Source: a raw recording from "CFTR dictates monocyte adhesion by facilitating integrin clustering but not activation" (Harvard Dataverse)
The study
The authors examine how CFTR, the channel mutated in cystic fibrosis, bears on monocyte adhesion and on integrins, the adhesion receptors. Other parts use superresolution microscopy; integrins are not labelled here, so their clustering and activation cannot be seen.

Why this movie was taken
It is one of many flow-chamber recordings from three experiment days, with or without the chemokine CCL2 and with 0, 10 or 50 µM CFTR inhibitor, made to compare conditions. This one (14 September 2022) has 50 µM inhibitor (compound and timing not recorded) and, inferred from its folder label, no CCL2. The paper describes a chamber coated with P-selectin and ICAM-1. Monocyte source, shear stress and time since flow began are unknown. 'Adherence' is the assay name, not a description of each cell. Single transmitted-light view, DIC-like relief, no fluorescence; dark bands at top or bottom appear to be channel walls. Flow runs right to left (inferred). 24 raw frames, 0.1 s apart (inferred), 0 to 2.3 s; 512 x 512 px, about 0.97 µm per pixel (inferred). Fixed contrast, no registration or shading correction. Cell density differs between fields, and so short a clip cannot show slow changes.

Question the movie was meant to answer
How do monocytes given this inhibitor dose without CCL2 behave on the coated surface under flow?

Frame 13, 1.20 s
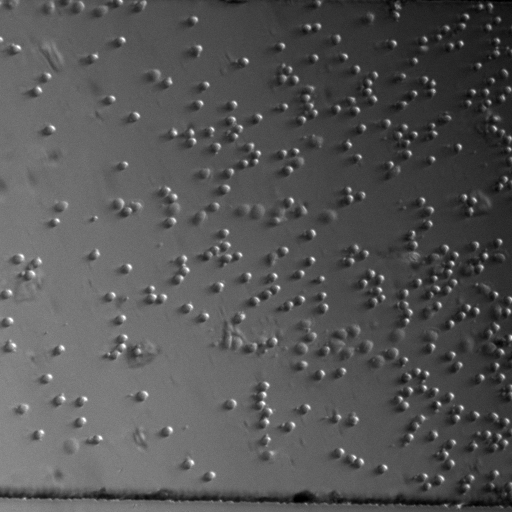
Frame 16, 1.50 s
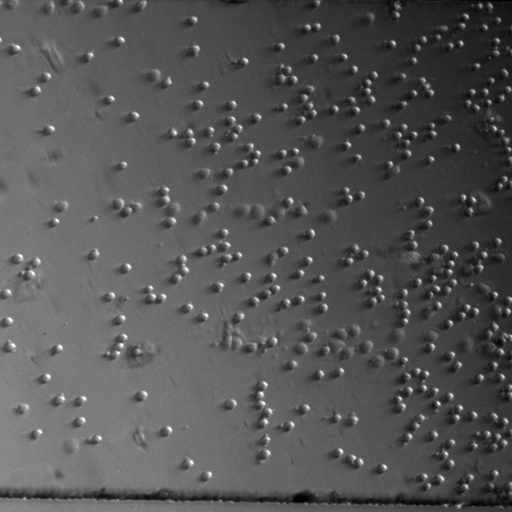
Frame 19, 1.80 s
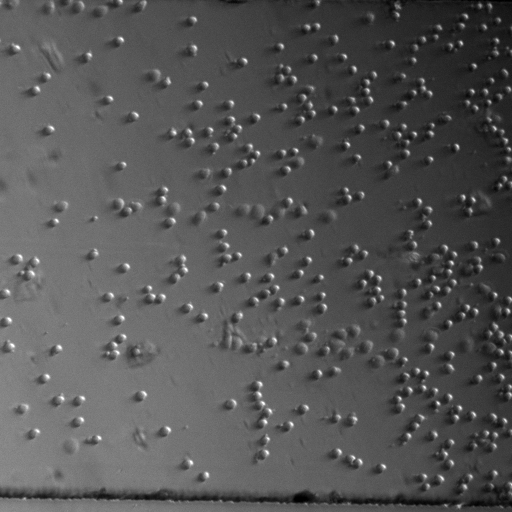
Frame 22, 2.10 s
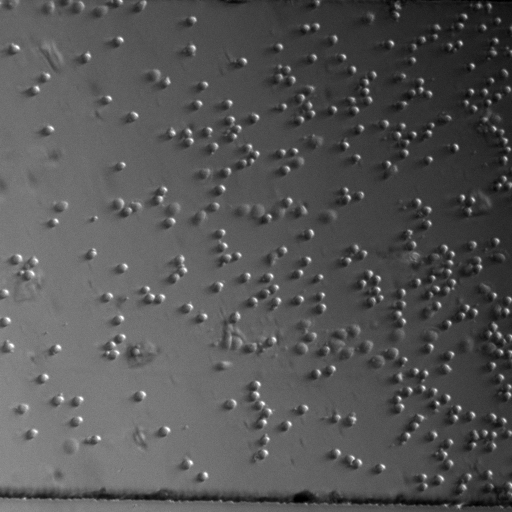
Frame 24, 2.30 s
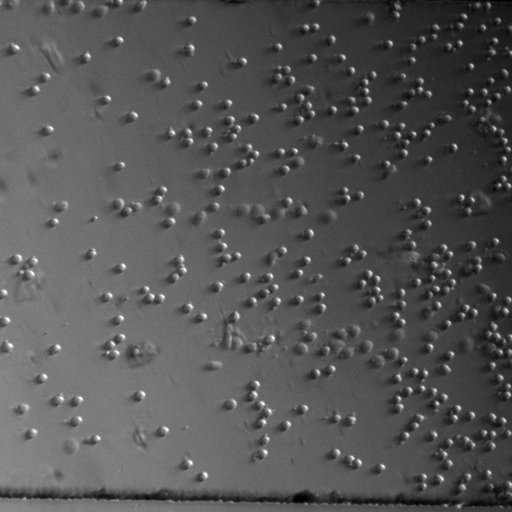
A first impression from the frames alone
Release may be passed from one monocyte to the next by a cell swept over them. Seen: a floor cell fades at 1.60 s, and its in-line streak crosses two slowly creeping cells at 1.70 s. Both dim and smear in that frame and are gone by 1.80 s, leaving streaks. A similar, weaker hint comes at 2.00-2.10 s, when a clump-edge cell shifts about 6 µm along the path of another lost cell. Inference: a near pass or hit adds enough transient drag or force to break a few load-bearing selectin bonds. If so, detachment is not independent between cells, and counts of adherent cells would depend on local density as well as on adhesion. No contact is resolved, so coincidence remains possible.

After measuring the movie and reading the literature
Monocytes may knock others loose; chance not excluded
In one flow-chamber clip, a white blood cell swept off the floor passed over two touching, already slipping cells, and both left within the same tenth of a second; when compared with equally slippery cells this could be chance, and five other clips showed no such case.

The tests that would settle this, faster imaging and a side view, cannot be run here, and the speed-matched test I could run does not support the trigger reading. Among cells already slipping fast, the only losses in 16 exposed cell-frames (12 cells) are this one pair, against 7 losses in 667 unexposed cell-frames; as one joint event its chance is about 0.15.

The described sequence is nevertheless real. A cell near the right edge fades in frame 17 and leaves a streak that continues across the field in frame 18. The streak overlaps, in projection, two touching cells about 280 px downstream. They are at full contrast in frame 17, reduced in frame 18 and gone in frame 19, when a broader streak begins where they had been. Partial dimming puts the streak at the pair by about 40 ms and their loss near 70 ms into the frame; this assumes near-continuous exposure and is inference. The passing cell appears to carry on.

The first reading noted that the pair was slowly creeping. In fact it had been peeling from its group since frame 11 at several times the usual speed. Such cells are often lost anyway: 6 of 256 fast cell-frames in this clip. A second case, a clump-edge cell that jumped about 5 um at frames 21-22, had begun to speed up by the step into the streak's frame.

Across six clips I grouped 49 automatic events into 45 units. Two, both in this clip, follow a strong streak in their own lane. At the stricter thresholds none of 19 time shifts reaches two, but at threshold 4 six do and at threshold 5 three do. Sideways shifts give none. The other 16 units here and all 27 elsewhere had no strong streak first, and the five other clips gave 84 exposed cell-frames without an event. Both positive cases were chosen beforehand by the reader. Cells in the lane that could be followed stayed in place.

So coincidence is the better bet, at about 55%, with a push or drag from the passing cell at about 35%. What is seen is order, overlap in projection and loss. Contact, height, force and selectin bonds are untested; nothing links this to CFTR inhibition, and an effect of crowding on adhesion counts was not measured.

The nearest paper opened shows that local flow above an adherent neutrophil changes with the position of another cell; another shows that one tether break gives a micro-jump. A limited search found no report of release passed between cells. The source paper could not be opened.

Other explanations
1. Trigger by the passing cell, about 35% (above). Tests needed: faster imaging to show whether the pair moves before arrival, a side view for contact, and many more streak passes. None can be run on these clips.
2. The two cells are coupled, so their loss is one event: near certain as a qualification. They touch.
3. A brief flow surge or vibration loosened source and pair: about 8%. Against: cells outside the lane show no mean step change in frames 16-21. A surge acting only on loose cells is not excluded.
4. Optical dimming by the overlying cell: under 2%. It crosses in milliseconds and the pair never returns.
5. Breaking of selectin bonds specifically: untestable; no bond or receptor is imaged.

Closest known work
Nearest opened: PMC3281875 (passages read): side-view flow study of tumour cells approaching, colliding with and leaving an adherent neutrophil. Local shear rate above the neutrophil varied with the other cell's position (58.9 approaching, 60.9 colliding, 78.3 in transient aggregates, 86.6 per s detaching). Same: another cell alters flow over an adherent one. Different: it concerns capture and drag, not release of the adherent cell. Left as new, if real: release of a weakly held cell by a passing freshly released one.
PMC4928115 (opened): breaking one load-bearing tether makes a rolling neutrophil micro-jump on P-selectin. Same: abrupt forward step. Different: no passing cell in the passages read.
PMC13685610 (opened): actin-cortex paper citing the source study; nothing on this in the passages read.
PMC4474963, PMC7013535: search abstracts only, not opened; adhesion models in flow.
Recalled, not opened: multiparticle adhesive dynamics and neutrophil string formation; leads only.

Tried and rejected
First hand tracker failed, replaced by detection and linking. Whole-row streak score was contaminated by moving cells, replaced by a masked upstream-lane score; it scores the visible frame-18 streak 10.4. Automatic events include cells that jumped and re-attached, such as (307,452) and (283,363), and tracking errors. The two lost source cells near the right edge have no usable upstream lane. Lane survivors sped up slightly at 19-20 (mean excess 0.22 px against 0.02 elsewhere, n=6, sd of others 0.28): too few and one to two frames late. My earlier 14-shift test counted the pair as two cells (3 cell events, mean 0.21; at threshold 5 a shift reached 2); the unit-level test in a check replaces it.
Could processing make it? The losses are visible in raw frames, with no global brightness jump between frames. The streak is seen best after subtraction, but is absent upstream of the pair in frames 17 and 19. Projection can make a pass at height look like contact, exposure averaging hides the order within a frame, and the short clip chosen for this event inflates its apparent rate.

